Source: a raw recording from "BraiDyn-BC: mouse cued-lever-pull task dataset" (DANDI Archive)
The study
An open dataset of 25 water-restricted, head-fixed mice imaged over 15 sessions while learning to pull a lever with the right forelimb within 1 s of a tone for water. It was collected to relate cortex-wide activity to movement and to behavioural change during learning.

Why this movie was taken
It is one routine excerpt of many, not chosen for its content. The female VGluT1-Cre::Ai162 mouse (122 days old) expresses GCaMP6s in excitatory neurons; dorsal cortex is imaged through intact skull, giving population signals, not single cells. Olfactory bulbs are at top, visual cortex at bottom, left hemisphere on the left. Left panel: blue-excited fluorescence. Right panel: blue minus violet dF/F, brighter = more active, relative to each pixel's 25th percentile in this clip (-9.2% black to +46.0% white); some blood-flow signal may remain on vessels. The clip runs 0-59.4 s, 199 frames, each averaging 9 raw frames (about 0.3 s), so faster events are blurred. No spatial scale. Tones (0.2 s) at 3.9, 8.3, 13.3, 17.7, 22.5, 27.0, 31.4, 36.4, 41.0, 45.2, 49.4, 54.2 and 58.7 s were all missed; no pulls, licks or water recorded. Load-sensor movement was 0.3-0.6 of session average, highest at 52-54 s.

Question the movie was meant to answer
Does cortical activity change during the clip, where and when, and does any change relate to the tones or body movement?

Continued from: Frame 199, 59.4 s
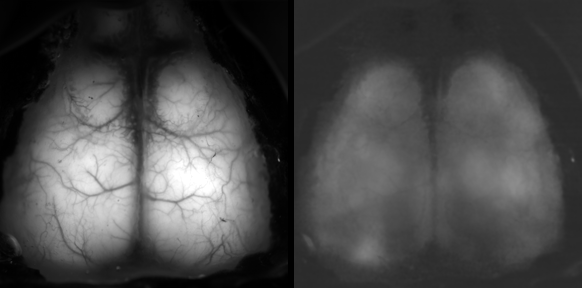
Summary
VGluT1-lineage excitatory neurons, read out through GCaMP6s, passed through recurring, mostly bilateral network states, probably shaped by callosal, thalamic and neuromodulatory coupling. Visual-retrosplenial cortex often alternated with anterolateral frontal, probably orofacial motor, cortex (11.7–12.3 s), although all were active together near 22.8 s. Large visual or posterior surges came at 11.7, 22.5 (right only), 27.0, 36.3 and 45.6 s and mostly collapsed within about a second. Paired lateral whisker/auditory and medial frontal hubs were strong at 36.0 s, outlasted the 36.3 s surge and ran down by 39.3 s. At 43.5 s activity sat in posterolateral visual cortex around quiet limb areas. Widespread troughs, near 3.0, 20.7, 30.6–33.3 (the deepest), 39.6 and 50–54 s, probably reflect reduced firing, with possible blood-flow residue. The cortex ended at 59.4 s in a more even state, with a left posterior focus and right central-lateral somatosensory activity.

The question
The movie answers partly. Activity clearly changes, across nearly all dorsal cortex and throughout the clip: compare 22.8, 33.0, 43.5 and 59.4 s. A tone response is neither shown nor excluded. Posterior cortex averaged about 5 percentage points higher at 0.3–0.9 s after the tone than in the second before, rising after 11 of 12 tones, but randomly shifted tone times gave as large a mean about 8% of the time. Several of these rises began before the tone (22.5, 27.0, 45.2 s), the largest steps at 22.5, 27.0 and 36.3 s fell in the 0.3 s containing it, and the 11.7 s surge had no tone. The same measure showed no rise in this mouse's day 11 clip of missed tones, and a clear one in another mouse that pulled after every tone measured. Sounds can raise visual cortex activity through small movements and arousal (PMC9905016). No left-biased forelimb motor activation followed tones, consistent with 13 misses. The movement link is unresolved: a frontal-lateral trough with bilateral limb and olfactory-bulb activity (51.6–54 s) overlapped peak movement, but it is one episode and began earlier. Visual surges coincided with slight brain displacement, so brief movements missed by the 2 s load averages remain possible.

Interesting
1. The lateral and medial frontal hubs usually rise and fall together (36.0–39.6, 52.5 s), suggesting a coupled whisker sensorimotor network. Confidence is moderate: much of the correlation (about 0.85) is shared with the whole cortex, the hubs separated at 46.8 s, and the lateral hub could be auditory. Atlas registration, whisker video and silencing one hub would test this.

2. Right posterolateral visual cortex often led or dominated (7.2, 22.5, 26.7, 29.1, 58.5 s), with the left following by 29.7 s after the 29.1 s event. This could reflect local excitability or unequal visual input; in other mice, monocular primary visual cortex is less bilaterally coupled than most areas (PMC6510533). Confidence is low to moderate, since the left led at 24.6 s. Darkness, eye tracking and onset timing across sessions would separate these.

3. Troughs recur, sometimes shifting backward while the olfactory bulbs rise slightly. Some are about 10 s apart, but their spacing is irregular and no rhythm in the cortex-wide signal stands out from noise in one minute. Arousal, sniffing and vasomotion are all possible. Confidence in a rhythm is low. Longer recordings with pupil and breathing, the violet-only signal, and tone-free or jittered-tone sessions would help.

